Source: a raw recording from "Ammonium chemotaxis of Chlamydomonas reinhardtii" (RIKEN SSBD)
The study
Petri dish assays of swimming green algae between a 21 mM NH4Cl agarose block and an ammonium-free block. Cells lie in ammonium-free liquid about 2 mm deep, at 10^6 cells/ml, under even white light in the published protocol. A gradient develops by diffusion over 24 h. Cells can also divide. Wild types, motility, phototaxis and ammonium-transport mutants and AGG1 lines were photographed.

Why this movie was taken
It is one of three similar ptx1 / CC-125 photo sets in the collection. Six dishes are seen from above. Bottom row: 20 mm blocks at top and bottom; the ammonium block is unmarked. Top row: no blocks, possibly a phototaxis assay under one-sided light. The photos are archived both as phototaxis mutant ptx1 (CC-2894) and wild-type CC-125, and a tag reads 4533; each dish's strain is unknown. Green is algal pigment, reflecting local density; single cells are not resolved. Frames 1, 2, 3, 5 and 9 are at 0, 3.1, 6.3, 12.1 and 24.8 h; the others are black. Scale is about 300 µm/pixel (estimated). Dishes were cropped, centred, rescaled and tiled; small shifts, exposure, tint and glare vary.

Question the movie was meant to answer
Does the distribution of algae in each dish change over about 24 h, and if so where and when?

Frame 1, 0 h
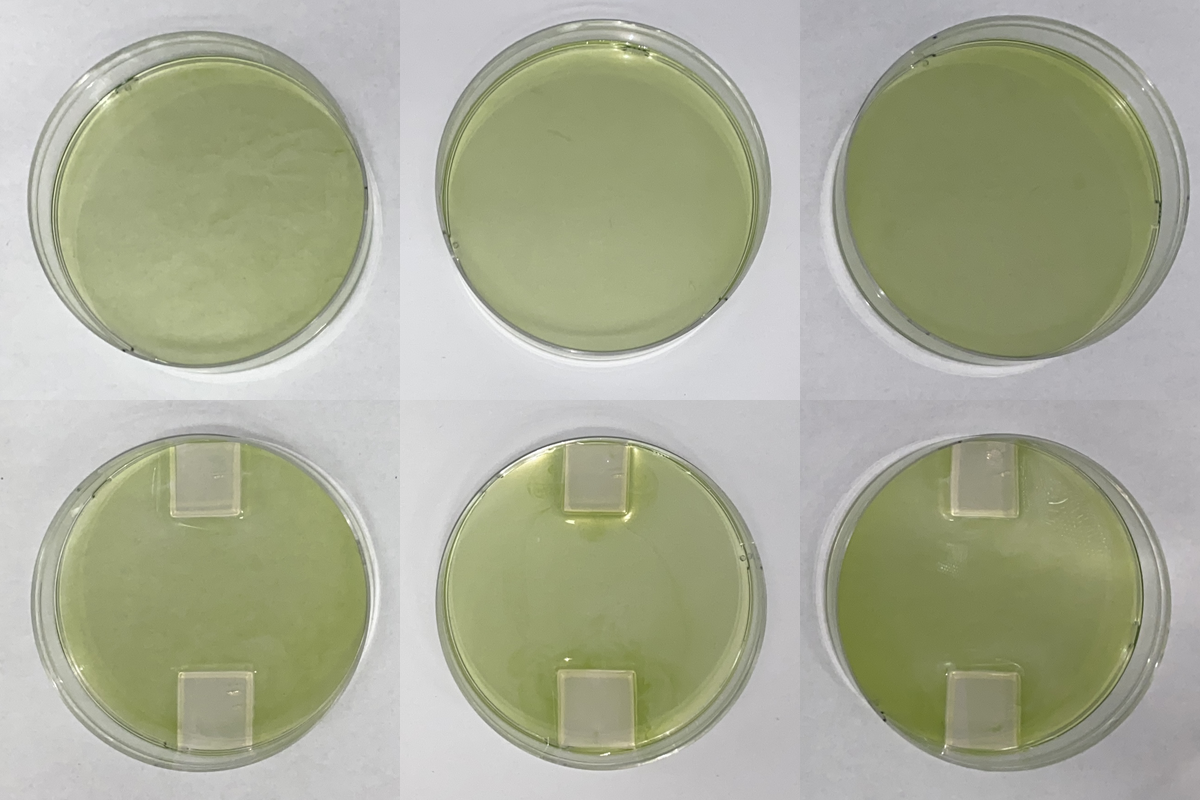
Each dish holds a shallow suspension of *Chlamydomonas*, a single-celled alga that pulls itself forward with two beating flagella, typically at about 100 µm/s. At this scale only the chlorophyll of the whole population shows, so pigment depth stands for local cell density. Ammonium is a preferred nitrogen source, and in the block dishes it should leak from one gel and spread only millimetres in the first hours and a couple of centimetres in a day. Cells that sense it could bias their swimming and gather near that source. In other work, ptx1 cells swim but cannot steer properly to light because their two flagella respond too similarly to calcium, so the strain can test whether ammonium attraction needs phototactic steering. Which dishes hold it is not known here.

At the start the algae are dispersed through every dish. The block-free populations are nearly uniform, with gentle shading. The block dishes are already mildly uneven, with denser pigment along one side of the right-hand dish and faint patches beside both gels in the middle one. All three carry slightly more pigment in the half with the lower gel, about 55–57% of the total. Since this tilt is present at time zero, it probably reflects pouring, block placement and lighting rather than chemotaxis. It is the baseline for judging any later accumulation.

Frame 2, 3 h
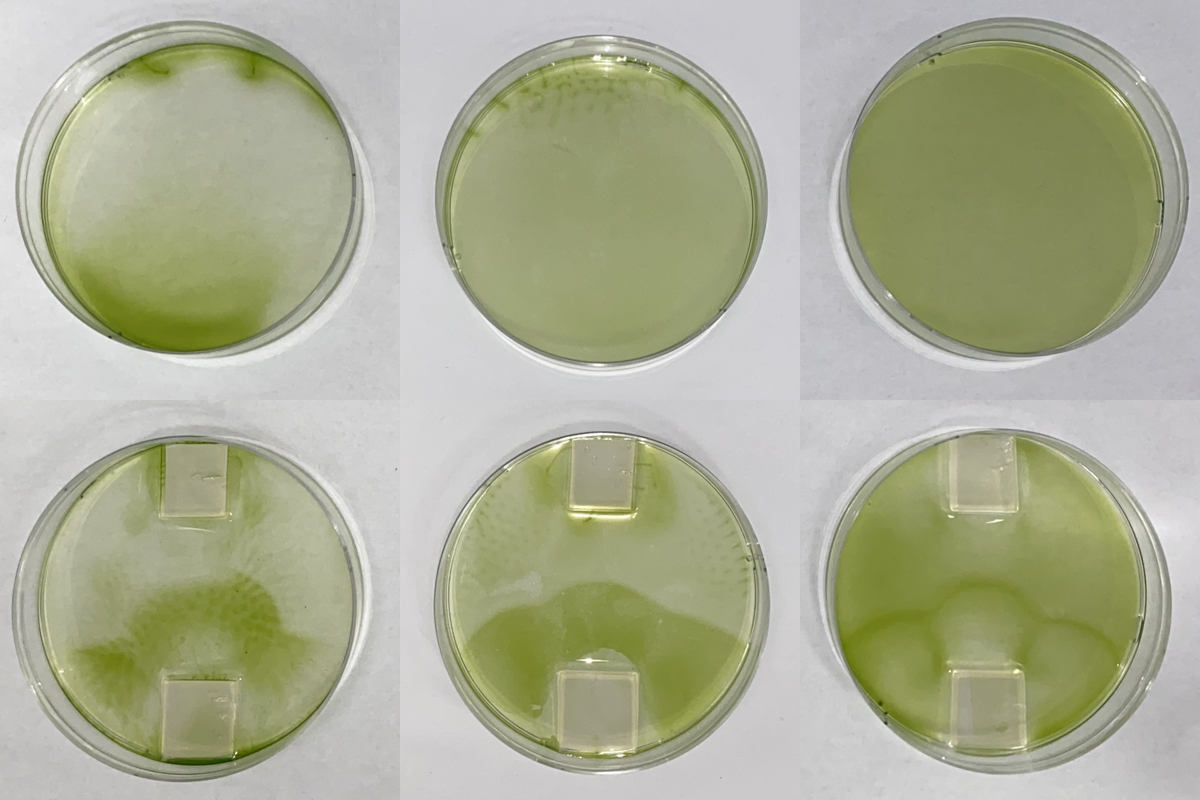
The algae have reorganised around one gel. In all three block dishes, pigment now forms three-lobed fronts facing the lower block's exposed sides, so that block is probably the ammonium source. The left population has drained much of the surrounding liquid and the middle one only partly, whereas the right one forms thin dense arcs around paler lobes. Cells also leave a pale collar next to the lower gel in all three dishes, widest in the right one, as if they avoid the strongest outflow or concentration. Smaller patches sit beside the upper gel in the left and middle dishes, so not every local gathering marks ammonium. Three hours is too short for division to explain this; cells have moved. The outer edges lie roughly 26–28 mm from the gel, well beyond my diffusion estimate, so cells may sense trace ammonium, or denser salty liquid may flow outward from each face, which would also fit the lobes.

Without blocks, the left population has cleared its centre and gathered mainly at the lower rim, possibly by phototaxis; the middle is nearly uniform with fine patches near the upper rim, and the right stays even. That patchiness, and the left block dish's mottled arc, resemble bioconvection, in which crowded upswimming cells sink in plumes. If a ptx1 dish is among the responders, attraction does not require normal phototactic steering.

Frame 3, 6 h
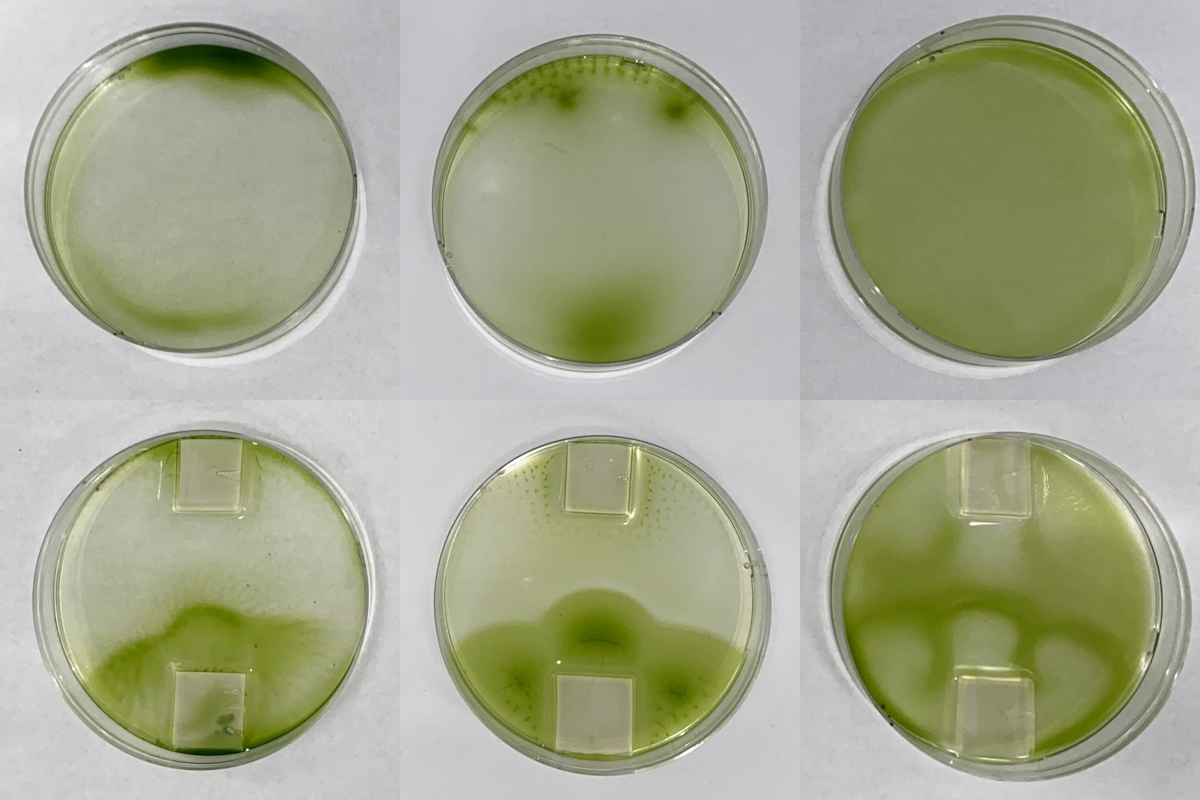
The algae in the left and middle block dishes are massing around the lower gel, while those in the right one lag. The crest of the left front has drawn in to about 18 mm from the gel, its pale gap has filled, the patches beside the upper gel have faded, and dense pigment now lies over or under part of the lower gel. The middle front has held its place, but cells inside it have massed opposite each exposed face, about 10 mm out, as expected if they climb a steepening ammonium gradient. About 70% of the pigment in both dishes is now in the half with the lower gel. The middle dish's patches beside the upper gel have broken into regular rows of spots, which resemble small bioconvection plumes.

In the right dish the lobes remain pale and clearings surround the upper gel too, but the dense border has thickened and its crest has moved inward from about 26 to 22 mm. The dish as a whole has barely shifted toward the lower gel, about 58% against 55% at 3 h. A slow approach by swimming cells or outflow holding cells at a boundary could each give this pattern.

Without blocks, the left population has shifted mostly to the upper rim, a crossing easily within swimming range, perhaps through a switch in phototactic sign, which other work links to reactive oxygen and light history (PMC8309459), or through changed light. The middle has begun to clear its centre toward both ends, with plume-like spots near the upper rim. The right has formed its first band along the upper rim over an otherwise even field. If columns share a strain, the right one is the slowest at directed movement.

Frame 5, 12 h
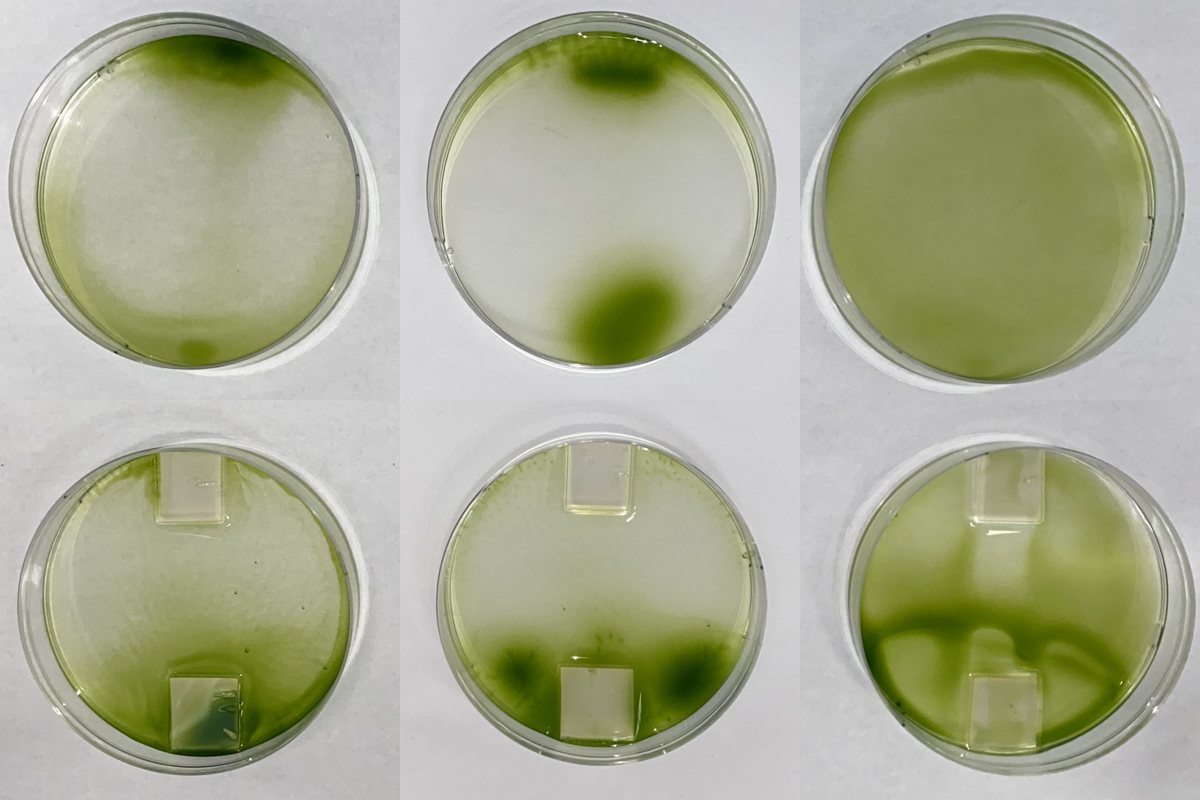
All three block populations now favour the lower gel. On the left, the separate front has gone and density rises steeply over the last 8 mm or so to the gel, with more pigment over or under the gel itself, as expected if cells keep climbing toward an ammonium source. Some pigment has returned beside the upper gel and along the rim, so attraction is incomplete.

In the middle block dish, the sharp front has dissolved and the central mass has largely dispersed, leaving two dense patches flanking the gel. About 80% of the pigment now lies in the half with that gel. Probably the gradient has broadened, with crowding or convection choosing where cells settle. The block-free middle population also condensed into two opposite masses, so ammonium is not needed for clumping, though it may bias where clumps form.

The right block population has joined in, later than the others. Its dense border has closed from about 22 to 14 mm from the lower gel, the liquid beyond it has thinned, and about 71% of the pigment is in the half with that gel, up from 58%. Lobes paler than their border remain inside it, so cells still stop short of the gel. Because the border is approaching that gel as the far side empties, slow attraction fits better than outflow alone, which should push cells away.

The left block-free cells remain mainly at the upper rim but have partly spread back. On the right, block-free cells now form a clear curved band along the upper rim and a weaker patch near the lower rim, with the centre still filled. That population therefore redistributes too, weakly and slowly.

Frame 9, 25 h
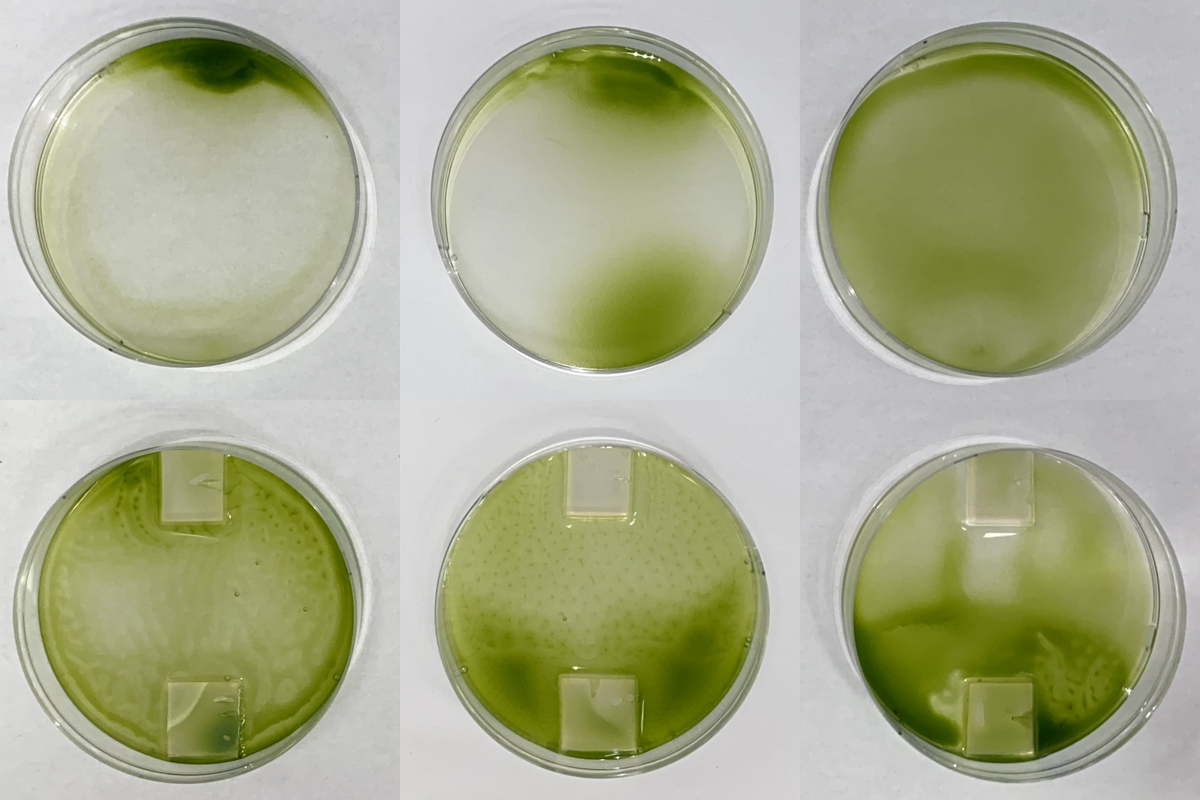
The left and middle block populations have loosened their hold on the lower gel. Left cells now spread through the dish and ring its rim, with a dense patch beside the upper gel, so the two halves hold about equal pigment. Middle cells have refilled the upper half but remain denser around the lower gel, with about 68% still on its side. Ammonium has probably spread, helped by mixing, and uptake may have flattened its gradient. Regular spots and wavy bands suggest bioconvection, which would stir cells and ammonium together. Pigment has increased in the block dishes, to about 1.8 times its starting level in the middle one, while the evenly filled right block-free dish has hardly changed. Division or chlorophyll recovery fed by ammonium probably contributes, since a general exposure change would brighten or darken both alike.

The right block population has instead kept gathering. It has filled most of the pale lobes and massed around the lower gel, leaving the upper half thinner, and about 77% of its pigment is now on that side, the highest of the three. The continued approach, and the pale network within the mass, suggest motile cells that respond slowly but keep responding while the other two dishes relax.

Without blocks, left cells have gathered more tightly at the upper rim, and the middle's two masses persist but blur. The right population keeps its band along the upper rim and now has a second, diffuse band across its lower half, with a paler pocket beneath. Its weak gathering here need not prevent a strong late response near ammonium, if the right-hand dishes share a strain.

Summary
*Chlamydomonas* redistributes by swimming, biased by cues such as ammonium and light, while crowding, gravity and fluid flow reshape its gatherings. Cells were dispersed at 0 h. By 3 h, three-lobed fronts faced the lower gel in every block dish, too soon for division to explain. Left and middle populations massed there at 6 h. By 12 h the left had closed on the gel, and the middle had condensed into two patches flanking it. The right-hand cells followed more slowly: their dense border closed from about 26 mm at 3 h to 14 mm at 12 h, and they massed near the gel by 25 h. By then the left population had spread and the middle partly so, probably as ammonium spread and was consumed.

Without blocks, left cells moved from the lower rim (3 h) to the upper (6 h) and stayed mainly there. Middle cells split into two opposite masses from 6 h. Right cells kept a filled centre but formed a band along the upper rim from 6 h and weaker lower bands from 12 h.

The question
Yes, distribution changes in all six dishes, least in the right block-free one. The share of pigment in the half with the lower gel rises from about 55% to 75% on the left and 80% in the middle at 12 h, then falls to 52% and 68% by 25 h. On the right it is 58% at 6 h, 71% at 12 h and 77% at 25 h. Two repeat sets show the same early left and middle gathering and the same later right-hand response. Where and when cells redistribute is therefore answered clearly at this coarse sampling. Why is only partly answered: attraction fits ammonium sensing, but the source is unmarked, no dish has two ammonium-free gels, and block-free cells also clump. In other work, in a narrow-lane assay, both wild-type CC-125 and ptx1 gathered at ammonium (PMC11621555). Strain identities are unknown here, so this movie cannot itself show whether ptx1 retains chemotaxis.

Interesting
1. Lobed borders match the gel's three exposed faces in every block dish, including the right one, where the lobes are pale (3–12 h). In both repeats the right dish has the same lobed outline but its side lobes are as dense as, or denser than, the liquid outside at 3 h. Solute outflow may set the boundary and cell behaviour decide which side fills. Fairly sure of the geometry, unsure of the cause. Test: dye-loaded gels, osmotically matched salt gels and immobilised cells.

2. Middle block-free cells hold two opposite masses from 6 to 25 h, whereas left cells cross the dish; both behaviours recur in the two repeats. The middle population may contain opposite phototactic signs, or light and convection may trap cells at both ends. Low confidence in the cause. Test: rotate or remove the light, then track cells sampled from each mass.

3. Plume-like spots appear by 3 h in the middle block dish and near the upper rim of the middle block-free dish, so ammonium is not needed for them. At 25 h they cover much of the left and middle block dishes, where pigment has also increased. Ammonium-fed growth may raise density enough to spread bioconvection. Fairly sure of the pattern, unsure of the link. Test: side-view imaging and cell counts with uniform ammonium.

